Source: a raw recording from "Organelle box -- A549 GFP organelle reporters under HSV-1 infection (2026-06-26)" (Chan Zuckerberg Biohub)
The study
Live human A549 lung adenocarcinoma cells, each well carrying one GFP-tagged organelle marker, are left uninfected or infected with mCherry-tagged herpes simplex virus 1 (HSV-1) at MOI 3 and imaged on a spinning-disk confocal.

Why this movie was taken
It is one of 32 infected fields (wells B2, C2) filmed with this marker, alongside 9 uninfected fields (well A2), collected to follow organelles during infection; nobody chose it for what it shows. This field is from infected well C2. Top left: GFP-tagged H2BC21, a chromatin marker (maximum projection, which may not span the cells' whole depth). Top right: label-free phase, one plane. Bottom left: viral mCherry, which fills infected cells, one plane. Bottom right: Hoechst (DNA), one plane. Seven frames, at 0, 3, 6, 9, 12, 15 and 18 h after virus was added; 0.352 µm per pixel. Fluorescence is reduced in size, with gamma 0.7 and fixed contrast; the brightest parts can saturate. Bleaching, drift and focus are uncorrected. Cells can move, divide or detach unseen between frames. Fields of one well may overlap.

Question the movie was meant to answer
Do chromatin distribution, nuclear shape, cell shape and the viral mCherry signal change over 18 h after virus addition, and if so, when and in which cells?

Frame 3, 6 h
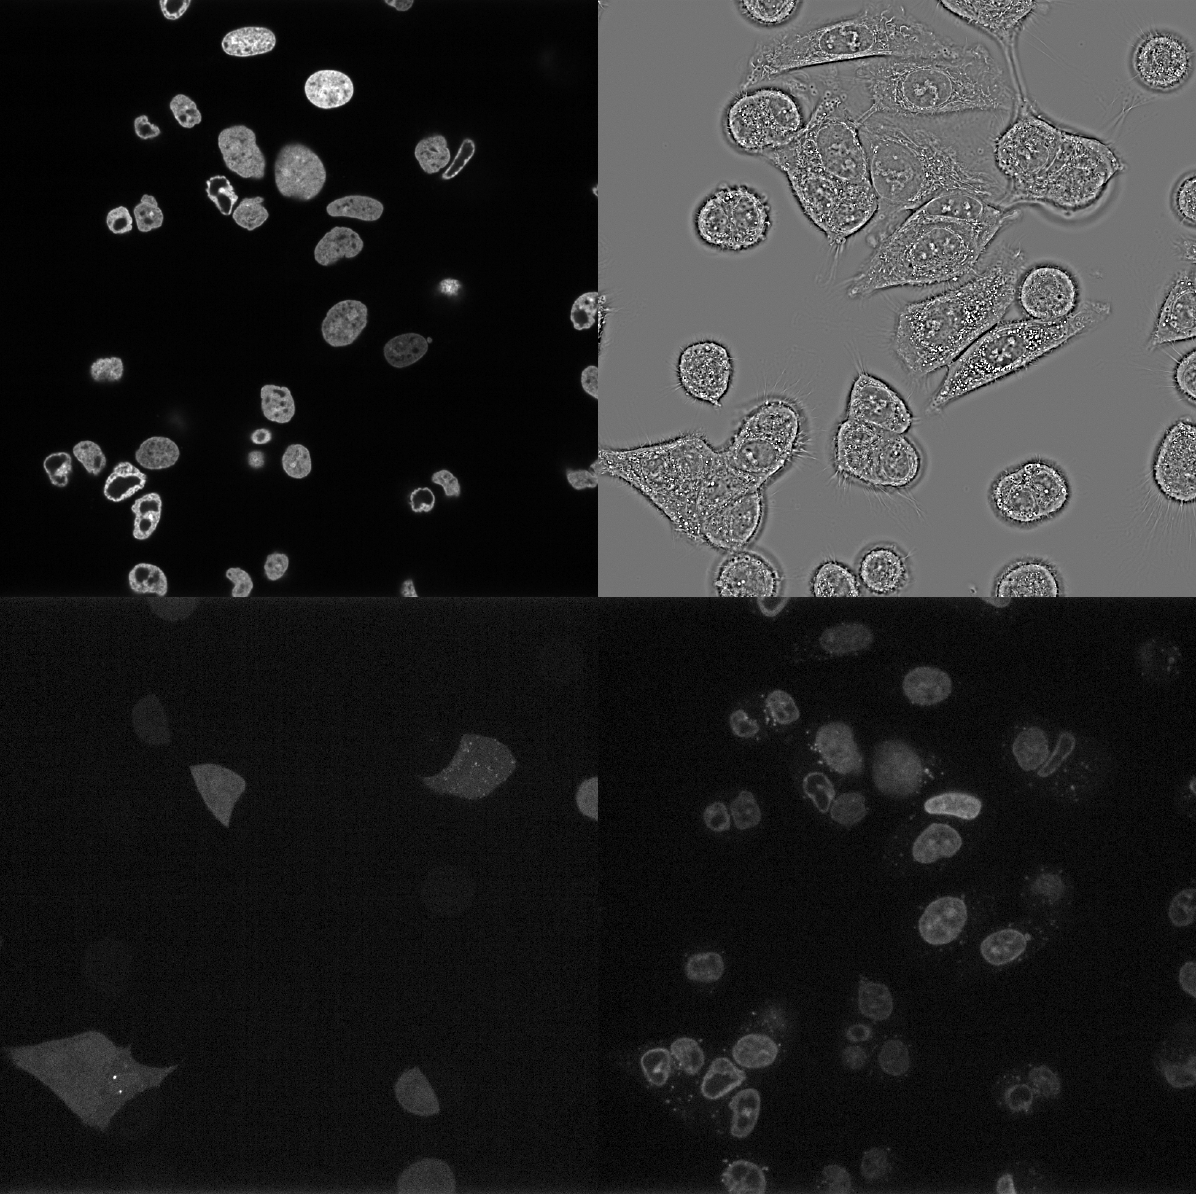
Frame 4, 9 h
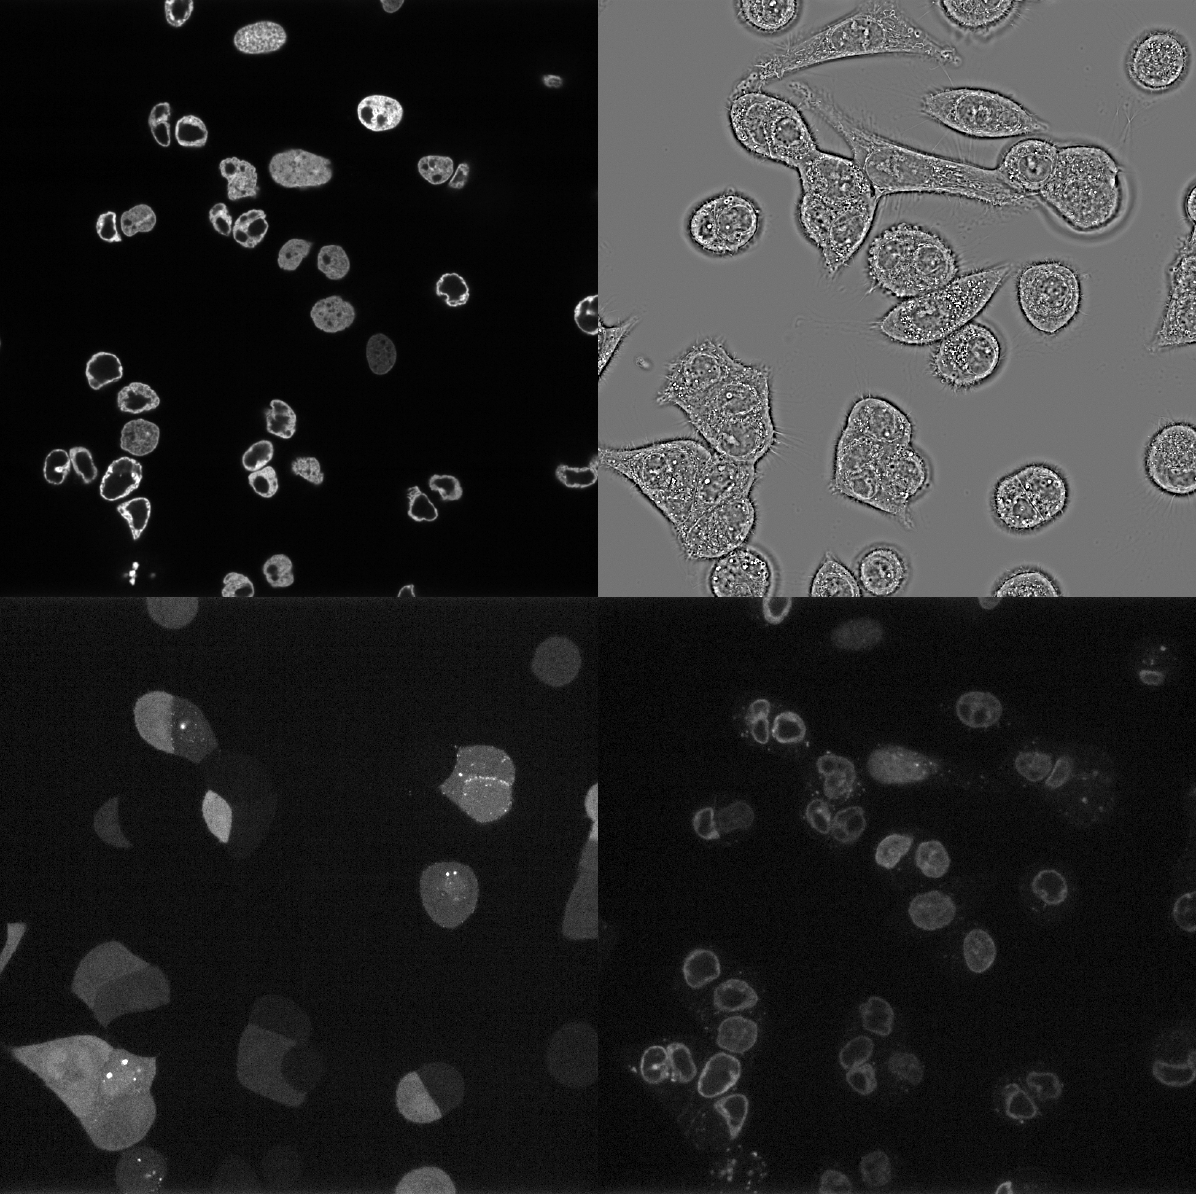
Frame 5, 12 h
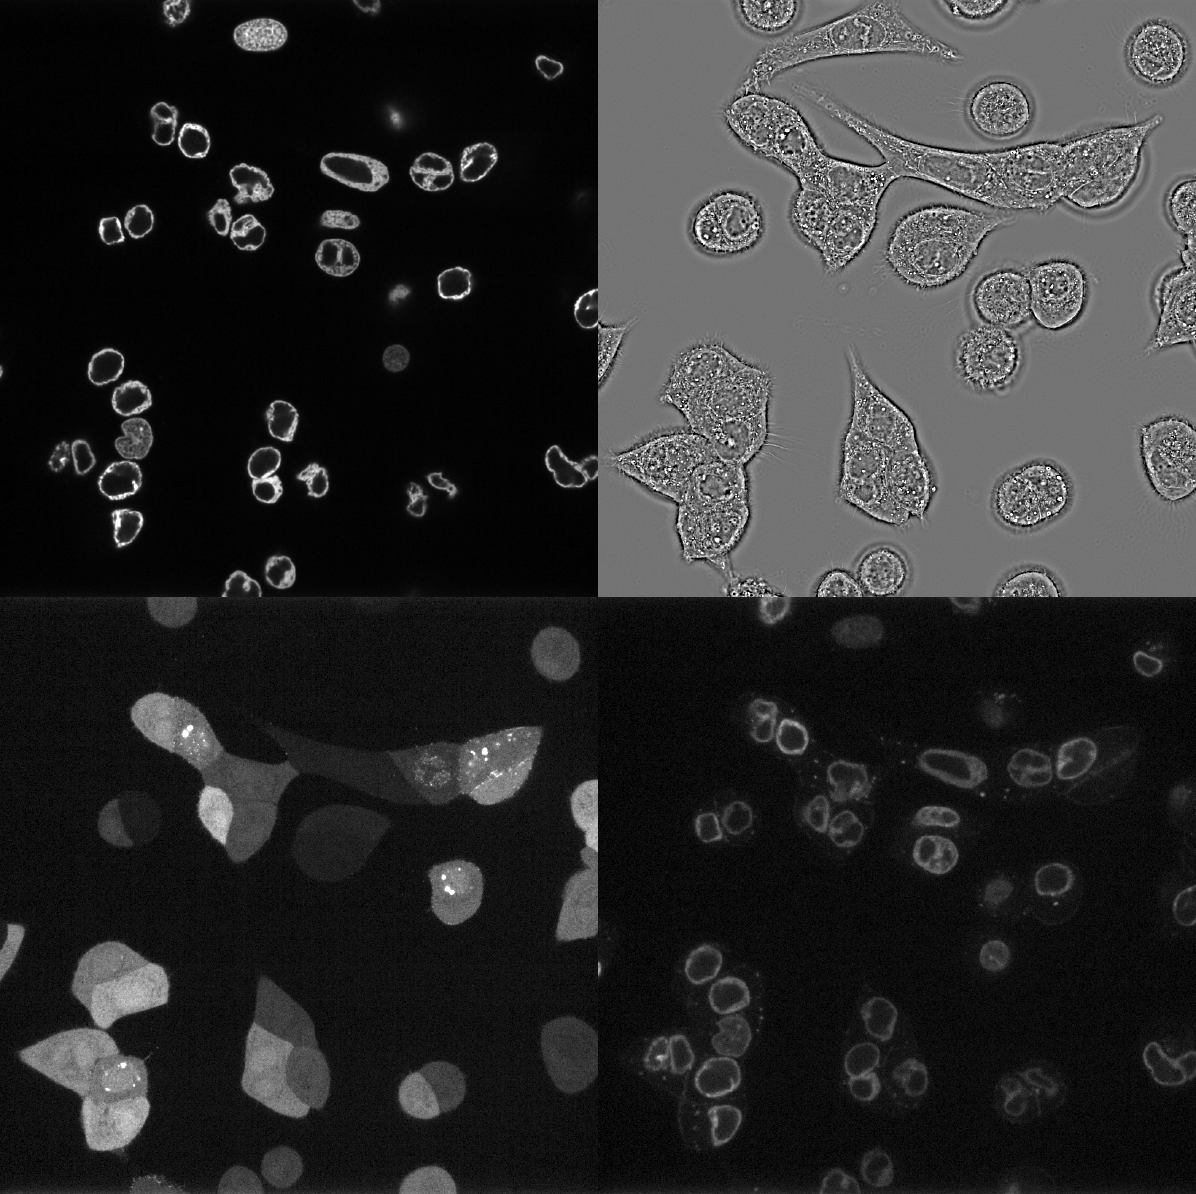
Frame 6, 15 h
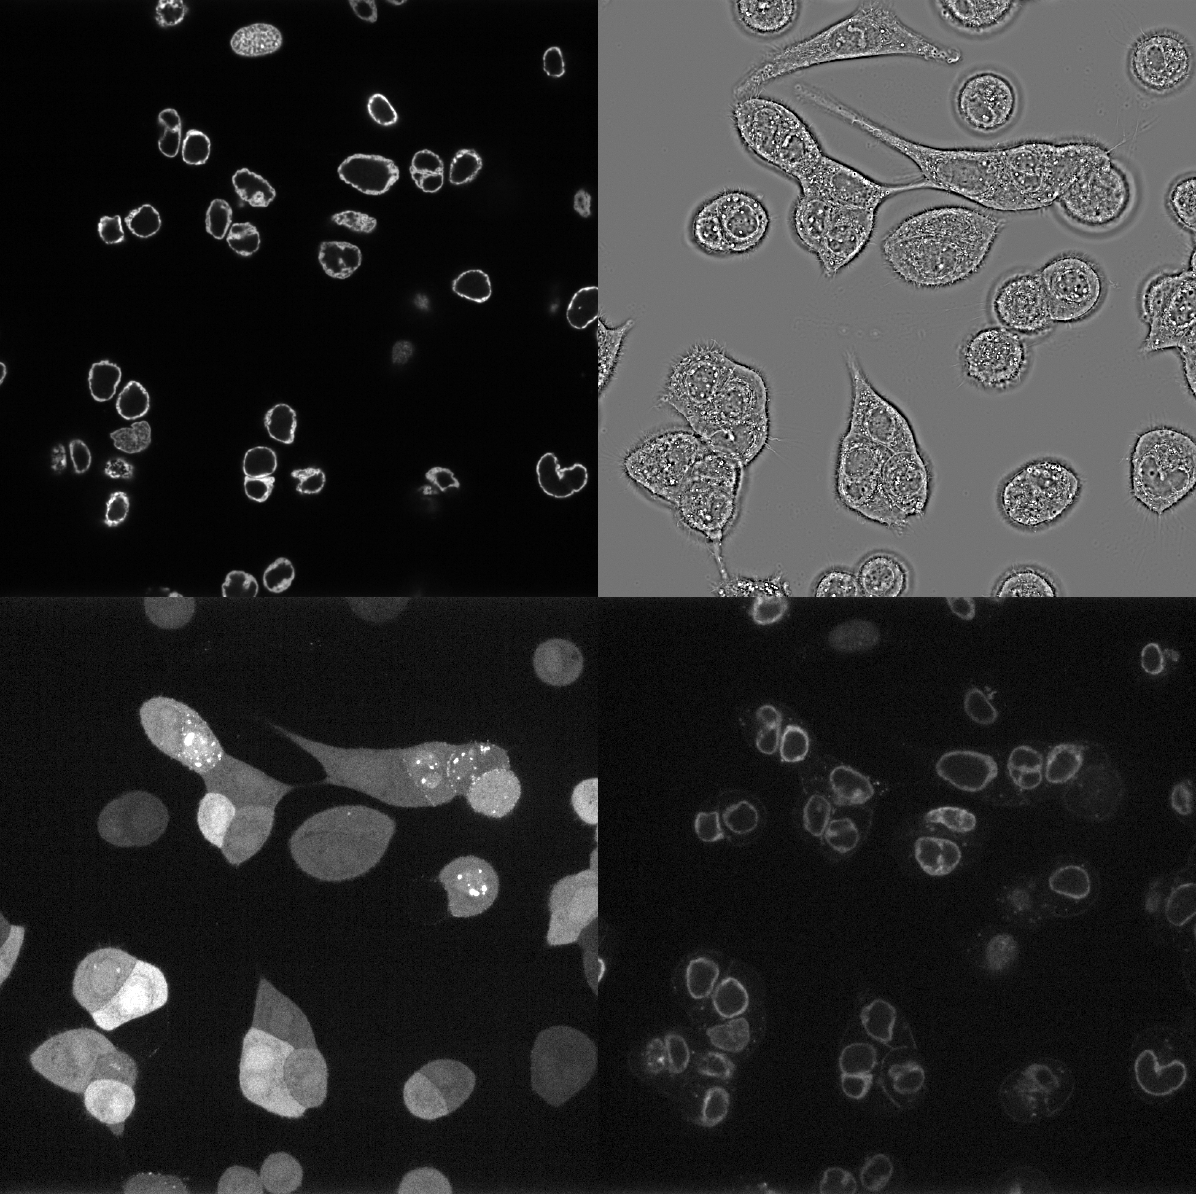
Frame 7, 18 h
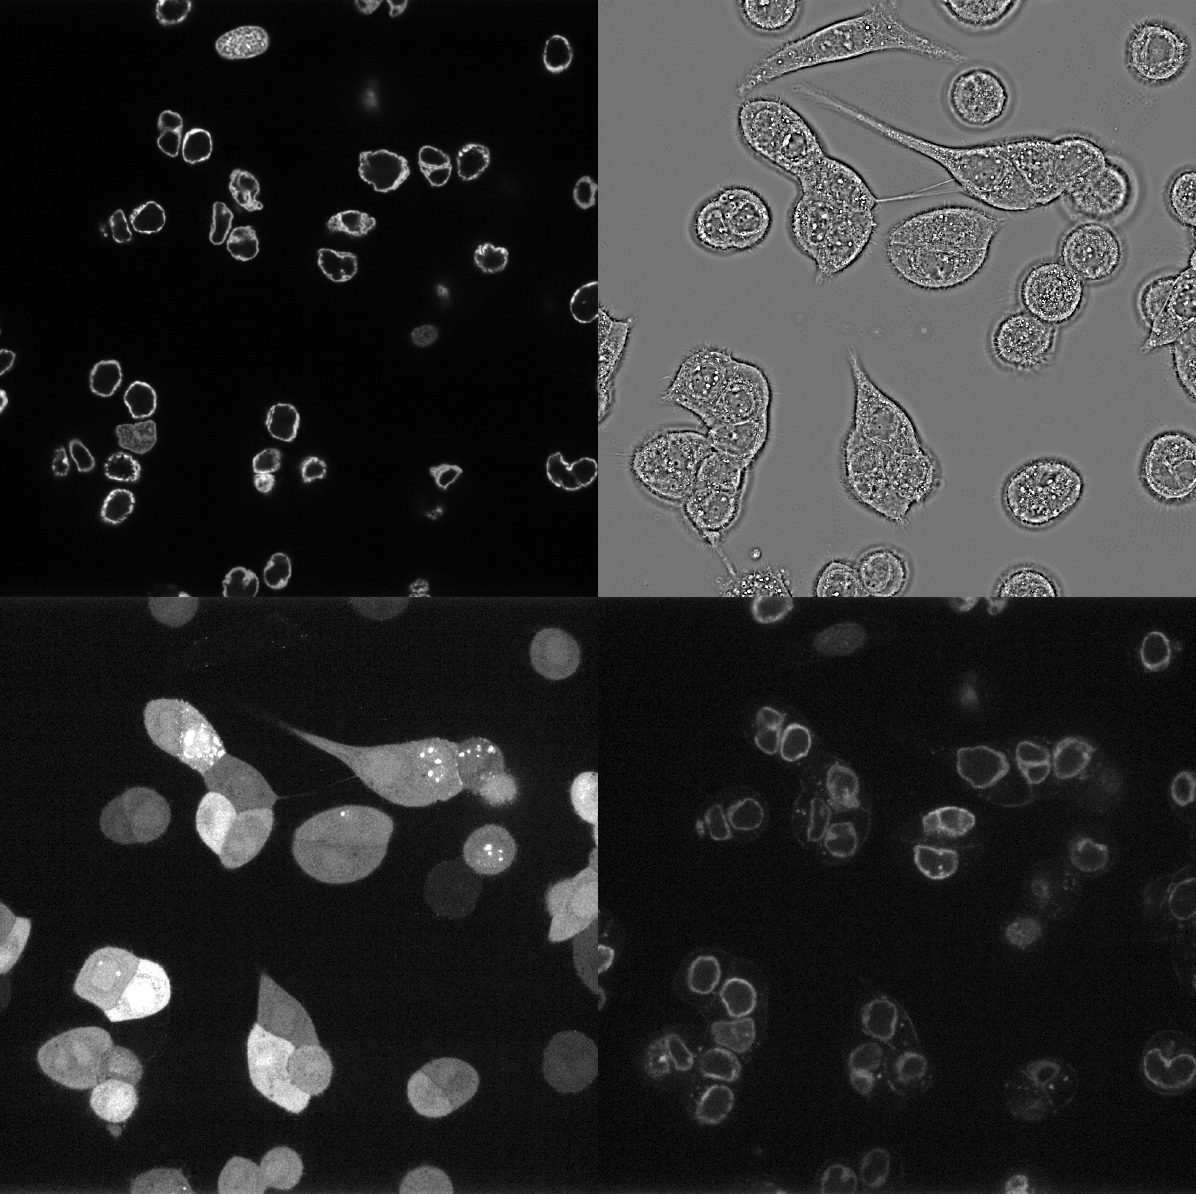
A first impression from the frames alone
Nucleus hollows into a replication-compartment-like shell but the cell never shows viral mCherry. Seen: the H2B voids open by 9 h. At 15 h H2B and Hoechst both give a sharp ring, yet mCherry stays at background through 18 h, while other hollowed cells became positive within about one or two frames. The single Hoechst plane cuts this nucleus cleanly, so focus is a weak explanation. Known: large compartments normally imply viral DNA synthesis. Inference: the genome may have lost or silenced the reporter, infection may have stalled between DNA replication and reporter expression, or the void may not be viral. The lag here is at least 9 h, against about 3-6 h in the left compact pair.

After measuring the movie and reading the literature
Infected-looking hollow nucleus without the viral reporter
In one cell of an HSV-1-infected dish the chromatin formed a thin shell, as in infected neighbours, yet the virus's red reporter was never seen through 18 hours; it was the only such case among 98 hollowed nuclei measured at 15 hours in four infected fields, and infection of this cell itself was not tested.

What would prove the first reader's reading, a viral stain in this cell, does not exist here, and one test I could run went partly against it. The observation itself holds.

In this HSV-1-infected field most cells open dark voids in their chromatin, press host DNA into a shell and fill with viral mCherry. One cell seems to do the first two without the third. It has the brightest H2B nucleus of those segmented at 6, 9 and 15 h, which helps to follow it from spread to spindle to isolated sphere. The nucleus is solid at 6 h, has voids at 9 h and is a sharp H2B and Hoechst ring at 15 h. At 12 and 18 h it is out of focus, so the shell is seen once and identity across 12 h is by eye. mCherry stays within the scatter of empty spots from 9 to 18 h, against about 300 units in typical nuclei. A rounded positive cell with its nucleus out of view is still bright.

Across four infected fields, 1 of 98 ringed nuclei at 15 h was at background, this one; other measures give 1 of 84 to 1 of 107. Nuclei ringed but dark at 9 or 12 h in other fields turned red later. In 91 tracked nuclei, 81 were red by the frame when voids appeared and 10 later; the two nominal 6 h lags do not survive inspection.

Against the reading: between 9 and 15 h this nucleus shrank to 0.59 of its area and its rim H2B fell to 0.74. Only 3 and 1 of 91 mCherry-positive nuclei hollowing over the same span went that low. It may be dying, partly out of the imaged depth, or not the same cell. The 9 h voids are within the size range of uninfected nuclei. No uninfected nucleus formed a ring by core/rim contrast (0 of 2 movies), but one of 535 scored as strongly voided by the second measure, and rounded interphase cells are nearly absent from the controls.

I still favour, without proof, an infected cell whose viral genome lacks or silences the reporter (about 40%), ahead of a stalled or dying infection (25%), a non-viral change (20%) and a swap or optics (15%).

There is no paper with the record. Chromatin shells in HSV-1 are described, as are variable onset and abortive infections that stop before compartments. I found no report of a shell-forming, reporter-negative HSV-1 cell, but one unstained cell is a caution about reporters, not a new result. Scoring all 32 infected fields and staining ICP8 would decide.

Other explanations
1) Infected but stalled, shut off or dying (about 25%). For: nuclear shrinkage to 0.59, rim H2B to 0.74, rounding. Against: the chromatin is more hollow at 15 h than at 9 h, mCherry usually appears by void stage, phase texture is like positive round cells (SD 42-46 versus 36-55).
2) Not viral: pre-apoptotic peripheral condensation or nucleoli (about 20%). For: shrinkage; the 9 h voids (133 px) are below the uninfected 99th percentile (193 px), so they alone prove little; PMC6832731 notes peripheral condensation as preapoptotic. Against: no such ring in uninfected fields; rim H2B fell rather than rose, which is not what simple condensation predicts. The uninfected fields have almost no rounded interphase cells (e.g. the isolated sphere in A_2_4 is mitotic), so rounding is essentially uncontrolled.
3) Cell swap across 12 h, a reporter pulse lost between frames, or optics (about 15%). For: identity is by eye; the area and H2B change could reflect a swap or a plane cutting part of a raised nucleus. Against: brightest-nucleus signature at 6, 9 and 15 h, no competitor cell, a defocused positive cell is still bright.

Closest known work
Nearest opened: PMC6832731 (passages read): HSV-1 compartments push H2B-ECFP and Hoechst to the periphery, tracked by EYFP-ICP4. Same shell; differs in that a viral marker was present. What is left as new is only one shell-forming cell without reporter.
PMC7948757 (passages read): eYFP-ICP0/gC-mCherry virus; late mCherry lags early signal, wide variation at MOI 3; cells without viral signal counted as non-infected. No hollow reporter-negative cell in passages read.
PMC5671993 (passages read): mCherry onset in single HSV-1-infected cells varies by more than 3 h at MOI 5; no chromatin criterion.
PMC6570482 (passages read): abortive HSV-1 infections that stop before replication compartments; this nucleus looks past that stage.
Not opened, abstracts only: PMC4234296, GFP of recombinant KSHV silenced while latent expression persists (reporter-negative infected cells, but latent gammaherpesvirus); PMC5161387 and PMC5138200, few genomes initiate expression per cell.

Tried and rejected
Faint mCherry hidden by scaling: rejected. Defocus: unlikely (one positive control cell), though a shared z for Hoechst and mCherry is not stated. Projection: a full-depth maximum projection fills voids rather than making them, and the single Hoechst plane shows the ring independently; but the GFP projection plainly does not span this raised cell (blurred at 12 and 18 h), so the area and rim drop may partly be a cut through part of the nucleus. Display gamma was undone; saturation does not matter for an absent signal. Ordinary void-before-mCherry lag: real in 10 of 91 tracks; only the two longest were inspected. Tracker lost the target at 12 and 18 h, so its lag is by eye plus manual photometry. Second negative round cell (397,360) is not hollow, hence no repeat.

